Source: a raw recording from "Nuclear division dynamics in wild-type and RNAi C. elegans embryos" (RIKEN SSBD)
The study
A collection of 3D time-lapse recordings of early C. elegans embryos, either wild type (N2) or with one gene silenced by RNAi, made to measure nuclear division dynamics.

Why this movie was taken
It is one recording of many, an embryo after RNAi of emb-30 (F54C8.3); the other movies listed with it are wild type. It was not selected for what it shows and may be uneventful. The strength of silencing is not stated. Imaging is label-free DIC: there is no fluorescent marker, and contrast comes from refractive differences. The six panels (three across, two down) are six focal planes of the same embryo, 3.5 µm apart, in reading order, so a nucleus can pass from one panel to the next; they are not six embryos. Scale 0.158 µm per pixel. There are 180 frames, 40 s apart, from 0 to 119.3 min; time since fertilisation is not recorded. Anterior is not marked. Each frame was shrunk and divided by its median brightness, so overall brightness changes over time are not meaningful. 23 frames are missing and appear black; these are gaps in the copy, not events.

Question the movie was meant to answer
When, where and how do nuclei divide in this embryo after emb-30 RNAi, and does this differ from wild type?

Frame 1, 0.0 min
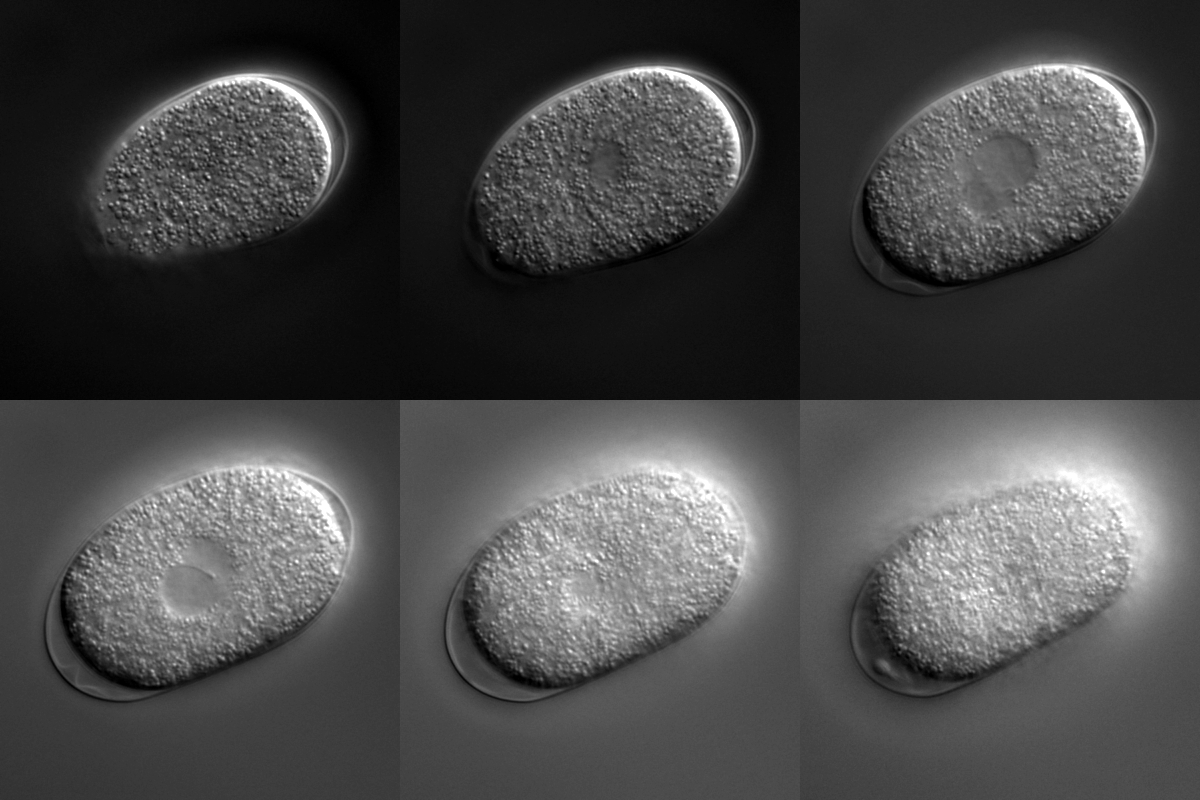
This is a one-cell C. elegans embryo just before its first mitosis, with its two parental pronuclei already together near the cell centre. They appear as smooth discs because they exclude the yolk and lipid granules that roughen the cytoplasm in DIC. One is sharpest in the third plane and its partner in the fourth, so the pair lies obliquely in depth. Both outlines persist and no furrow is present, which fits late prophase.

Normally, sperm-derived centrosomes and dynein bring the pronuclei together, the pair centres and rotates, the envelopes break down, and a posteriorly displaced spindle divides the zygote into a larger AB and a smaller P1.

emb-30 encodes the APC4 subunit of the anaphase-promoting complex, the ubiquitin ligase that marks securin and cyclin B for destruction, allowing chromatids to separate and mitosis to end. In other work, strong loss arrests embryos in metaphase of meiosis I. Pronuclei here imply that this embryo got past that block, so silencing is probably partial or late. A small body under the eggshell at one end, in the deepest plane, may be a polar body, which would hint at the anterior pole. The test now is whether the embryo enters mitosis on time but lingers before anaphase.

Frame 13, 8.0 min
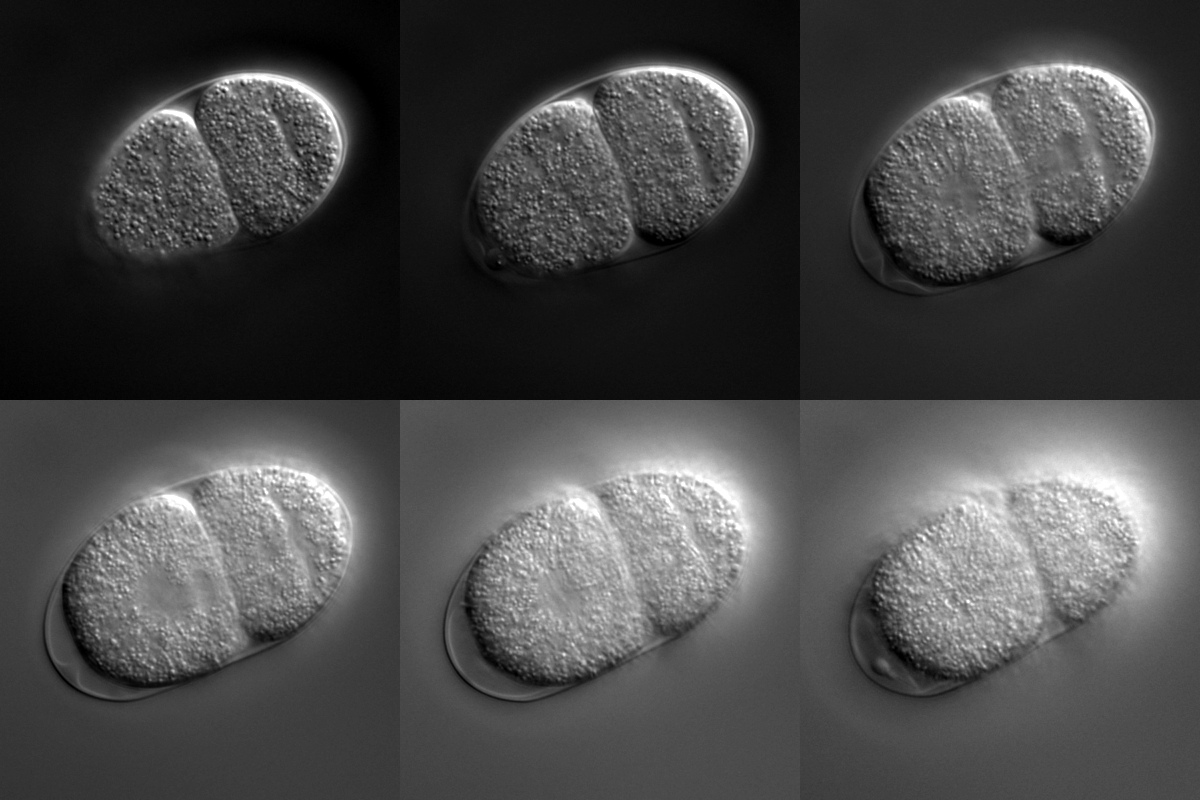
The zygote has completed its first mitosis without an obvious metaphase arrest, so enough APC activity probably remained to trigger anaphase and mitotic exit. The pronuclear outlines fade by 1.3 min and are lost by 2.7, consistent with envelope breakdown. Granule-poor spindle and aster regions then spread along the long axis. Opposing furrows are deep by 6.7 min, and two cells are separated by 8.0. Breakdown to furrowing in roughly 4 to 6 min is close to usual wild-type timing, although 40 s sampling and unresolved chromosomes could hide a short delay or a segregation error.

The division is unequal: the larger cell, on the side of the putative polar body, is probably AB, and the smaller is P1. This supports intact PAR polarity and posterior spindle displacement. Granules radiate around AB's clear centre, marking its aster. A transverse stripe crosses P1; its deeper part could be the flattened posterior centrosome typical of telophase, but its shallow part suggests a cortical fold. Neither daughter yet shows a crisp nucleus.

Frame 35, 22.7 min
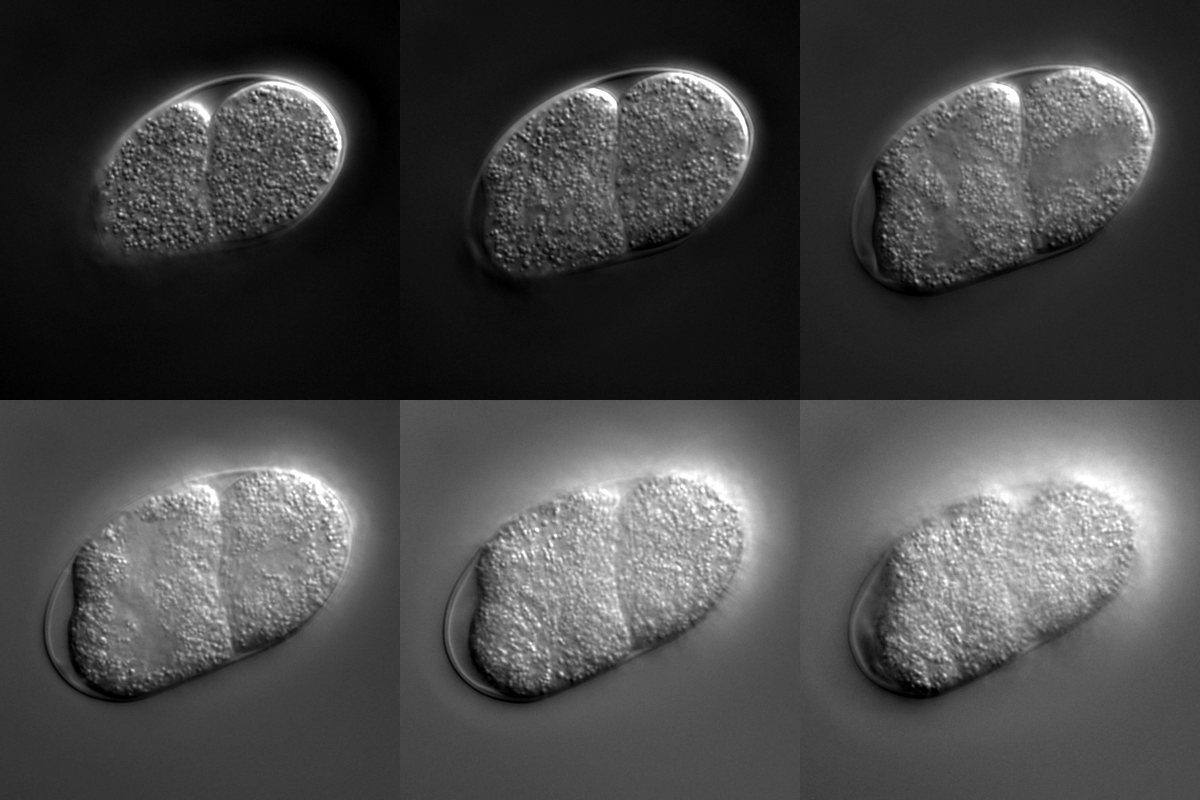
AB has gone through a second interphase and is now dividing without a visible metaphase hold. Both daughters rebuilt smooth nuclei by 10.7 min. AB loses its nuclear outline between 18.0 and 20.0 min and by 22.7 has a notch in its anterior cortex, probably the start of the furrow, so breakdown to furrowing took under about 5 min. This again suggests enough residual APC activity for anaphase.

AB's granule-free asters lie in shallow and deep planes at 20.0, so its spindle was probably steeply tilted. By 22.7 its clear zone runs across the embryo within the middle planes, as if the elongating spindle tipped over in the confining eggshell.

P1 lags: its nucleus is crisp at 18.0 and fades at 20.0, and its clear spindle region now lies along the long axis, with no furrow. This asynchrony and the roughly perpendicular spindles resemble wild type, supporting intact AB/P1 polarity. P1's stripe has gone by 10.7, which favours a transient cortical fold.

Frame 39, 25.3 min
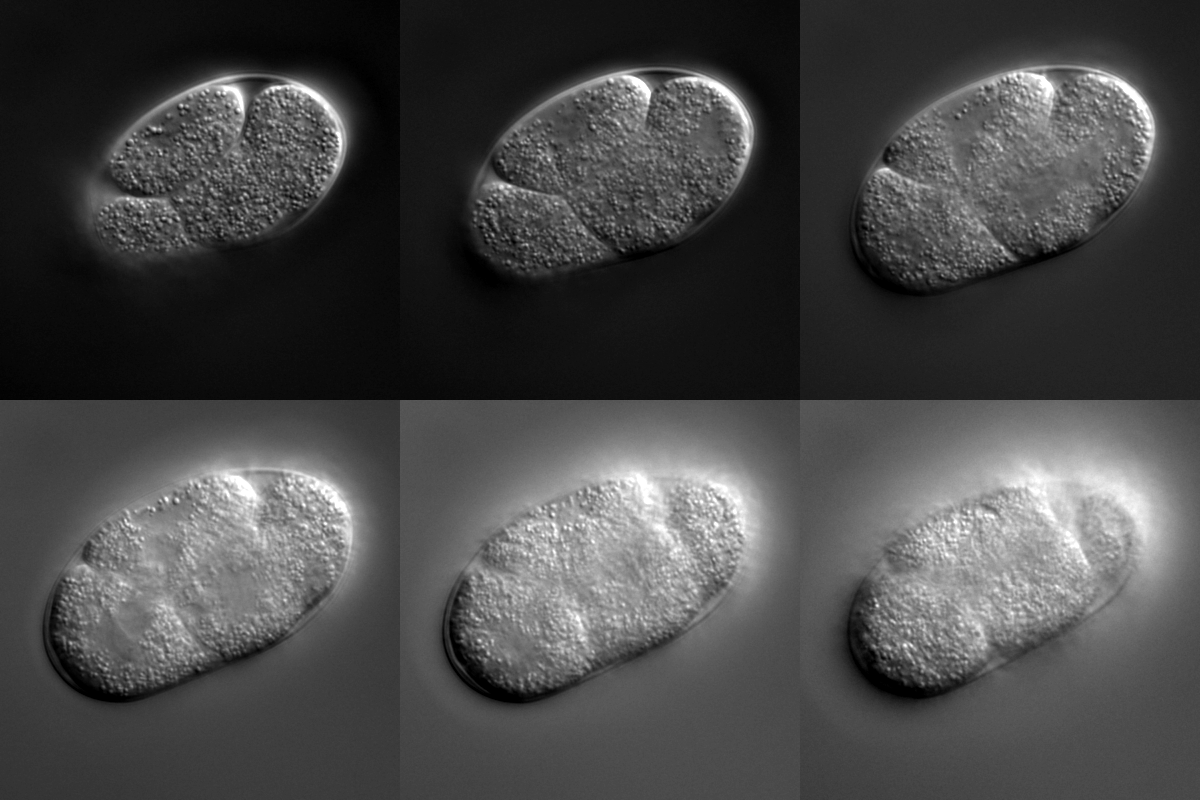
AB is completing cytokinesis, and its division is reshaping the embryo. The anterior notch deepens steadily, cutting through the shallow planes by 24.0 min and well into the middle planes by 25.3. The contractile ring therefore closes unevenly, mainly inward from the anterior, shallow side, as is common in early C. elegans embryos. Two to three minutes from notch to nearly separate daughters indicates brisk mitotic exit, again arguing against strong APC loss.

As AB's spindle axis swings within the shell, one daughter slides posteriorly along P1: their cleft shifts toward the posterior, while P1's opposite side extends beneath the other daughter along an oblique boundary. The posteriorly sliding cell is probably the future ABp and the other ABa, as in the wild-type skew that marks the dorsal–ventral axis.

P1 keeps its clear spindle zone along the long axis. A cleft near its posterior end in the deepest planes could be its first furrow or the edge of the overlapping AB daughter. No daughter yet has a crisp nucleus.

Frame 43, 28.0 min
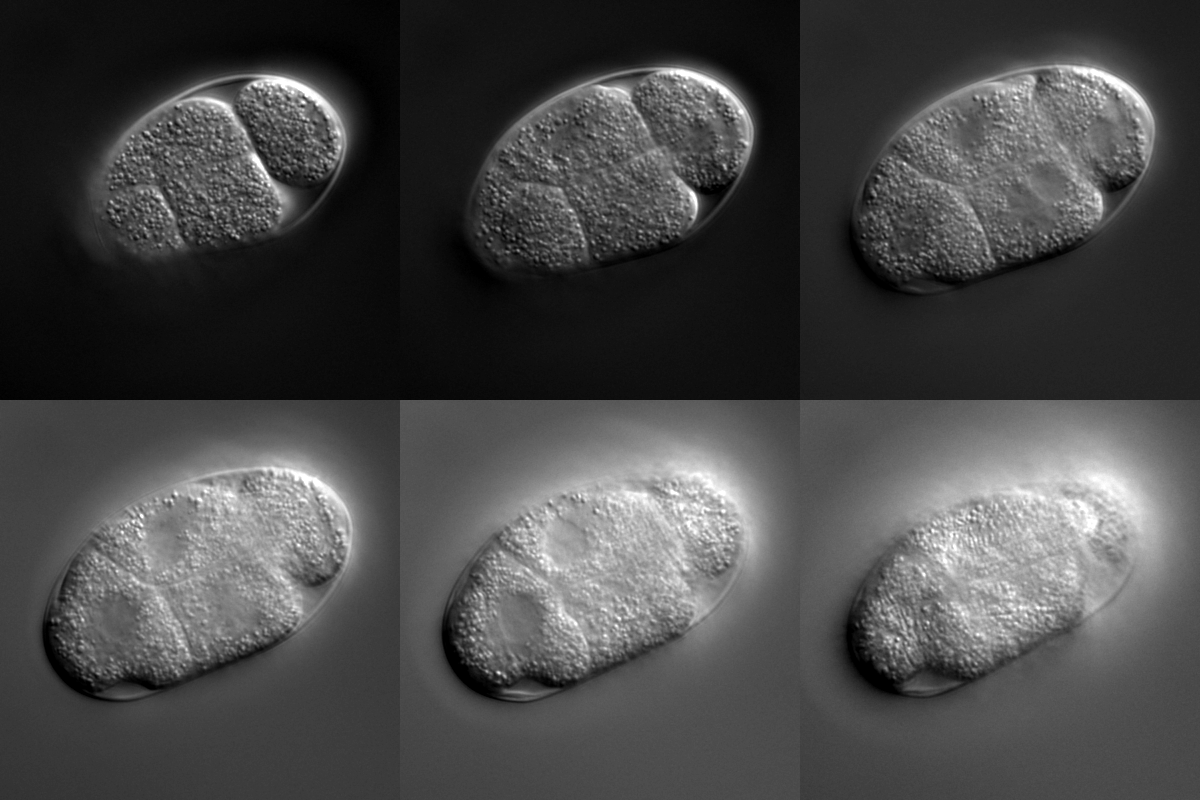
The embryo has finished its second round of division and now has four cells, so both two-cell blastomeres have passed through mitosis without a visible arrest. Between 25.3 and 26.0 min P1 cleaves: a new transverse boundary sets off a rounded cell at the posterior end, and its sister is left as a central cell, each drawing away from the eggshell between them. The cells then settle into a rhombus: probably ABa at the anterior, P2 at the posterior, and ABp and EMS between them and touching.

Nuclei re-form in lineage order. The anterior cell, probably ABa, has a smooth nucleus by 26.7 and the probable ABp by about 27.3, while the P1 daughters are still in telophase; EMS follows at about 28.0 and P2 has only a granule-poor area. Envelope reassembly needs cyclin B destruction, so APC activity was probably sufficient in both lineages, though DIC would miss lagging chromosomes.

The deep posterior cleft at 25.3 was therefore P1's own first furrow, and the oblique boundary remains the AB–P1 border. AB daughters re-entering interphase a minute or so ahead of P1 daughters keeps the AB-first asynchrony of wild type.

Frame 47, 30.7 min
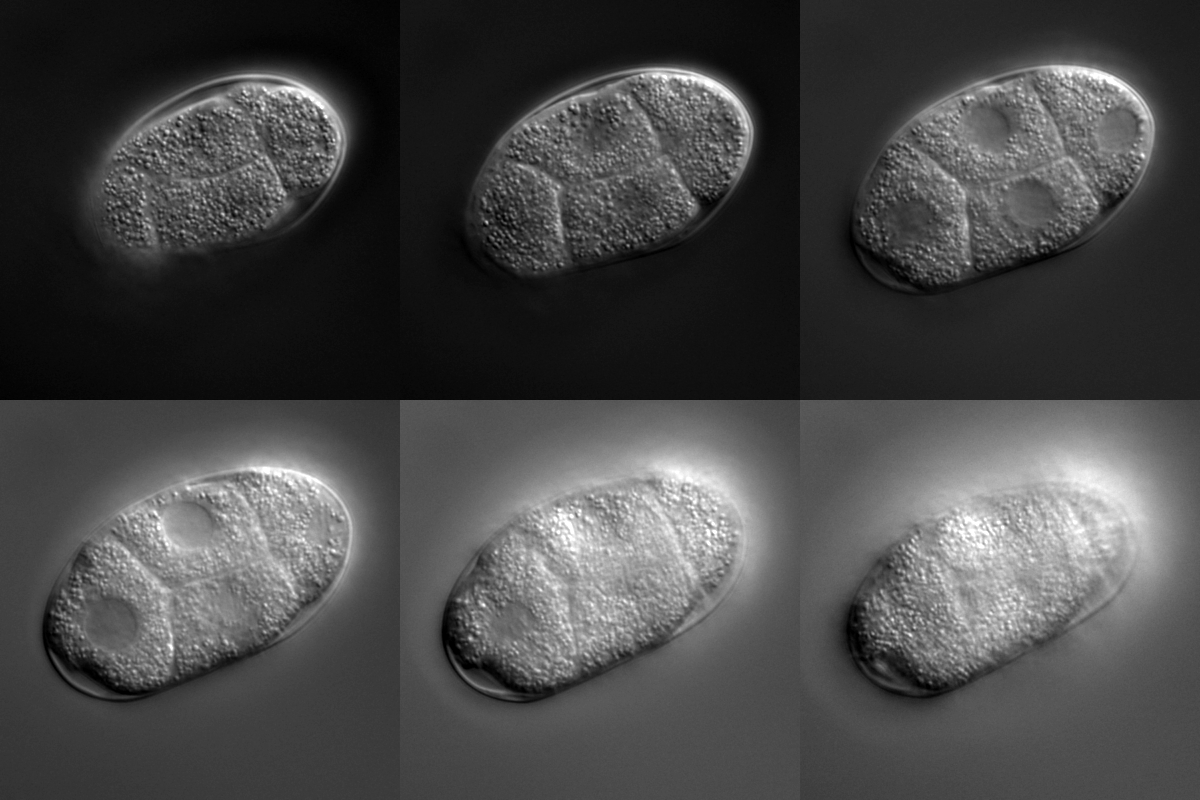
All four cells are now in interphase, and the embryo is relaxing into a compact rhombus. Nuclei are rounding up and sharpening, including the smallest, in the posterior end cell, which is distinct by 29.3 min. Nuclear import and chromatin decondensation probably drive this, which implies that mitotic cyclin–CDK activity has fallen in both lineages. Each cell shows one obvious nucleus and no clear micronuclei, so gross segregation failure is unlikely, though DIC cannot exclude aneuploidy.

As mitotic cortical tension presumably subsides, the rounded cells flatten against one another and the eggshell, closing the gap between the posterior cell and its central neighbour. The other central cell and its nucleus shift toward shallower planes, and by 30.7 all four nuclei share the third plane.

The small, late nucleus marks the posterior cell as P2, and its sister across the closing gap as EMS; the cell that rose into the middle planes is then ABp. P2 finishing last fits the normal delay of the P lineage.

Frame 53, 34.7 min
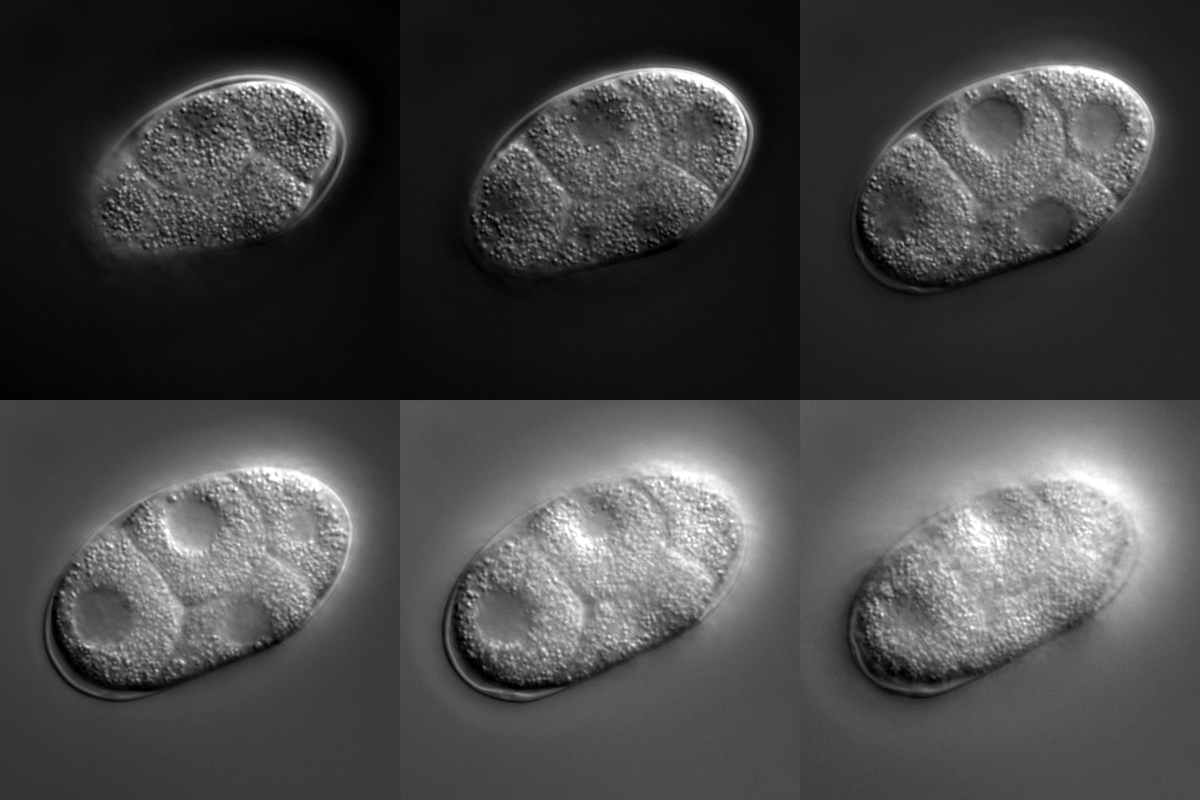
All four cells remain in interphase: their nuclei have swollen and sharpened, and every envelope is still intact at 34.7 min. Growing nuclei probably reflect continued import and chromatin decompaction, with S phase likely overlapping. The two presumed AB daughters, ABa at the anterior end and the central ABp, have the largest nuclei, while presumed P2's remains smaller, which fits its smaller cell and later birth. No mitotic hold can be judged here, because no cell has entered mitosis.

Meanwhile the cells slide against one another. Presumed EMS and its nucleus shift posteriorly along the eggshell, gradually from 32.7 min, while P2 is confined to the ABp side of the posterior end. The P2–EMS contact, initially nearly transverse, becomes oblique, and ABa bulges toward the centre. Cortical tension, adhesion and shell confinement probably drive this packing. P2 still touches both central cells; in wild type these contacts carry Notch signalling to ABp and Wnt/Src signalling to EMS, neither visible in DIC.

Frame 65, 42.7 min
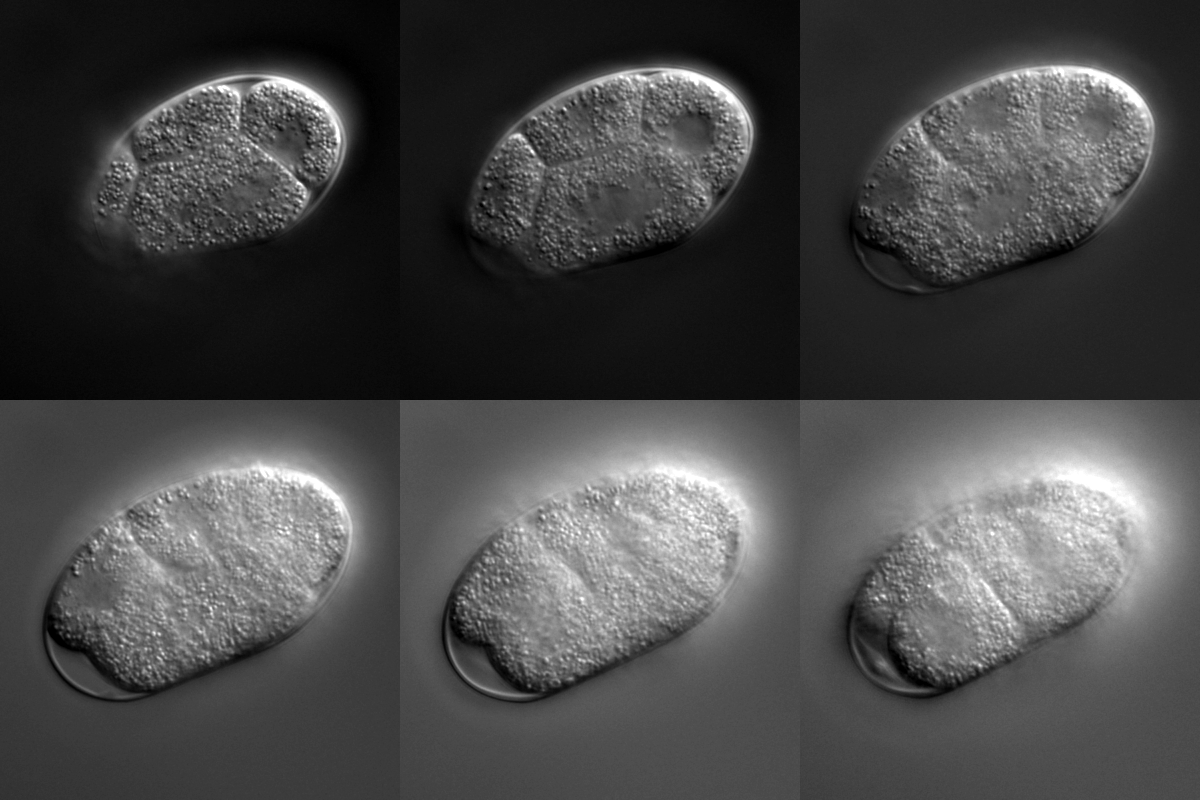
ABa, ABp and EMS are in mitosis almost together, with only P2 still in interphase. All three nuclei lose their crisp outlines between about 37.3 and 39.3 min. ABa's becomes a broad granule-poor clearing. ABp's is replaced by a dark-centred, granule-free spot that recurs from the second to the fifth plane, as expected of asters seen end-on in a spindle running through depth; it is easily mistaken for a persisting nucleus. EMS's clearing instead stretches along the anterior–posterior axis, the normal orientation for a division into MS and E, which in wild type depends on contact with P2. P2's nucleus is still distinct at 42.7.

Between 41.3 and 42.7 a cleft cuts into the anterior end, and a rounded cell stands out in the deepest planes: ABa is cleaving into shallow and deep daughters. Envelope loss to furrowing takes roughly 3 to 5 min, so ABa shows no sustained metaphase hold.

EMS has no furrow by 42.7, and ABp's is not resolved. EMS enters mitosis within about a minute of the AB daughters, closer behind them than the usual couple of minutes, although 40 s sampling blurs the difference.

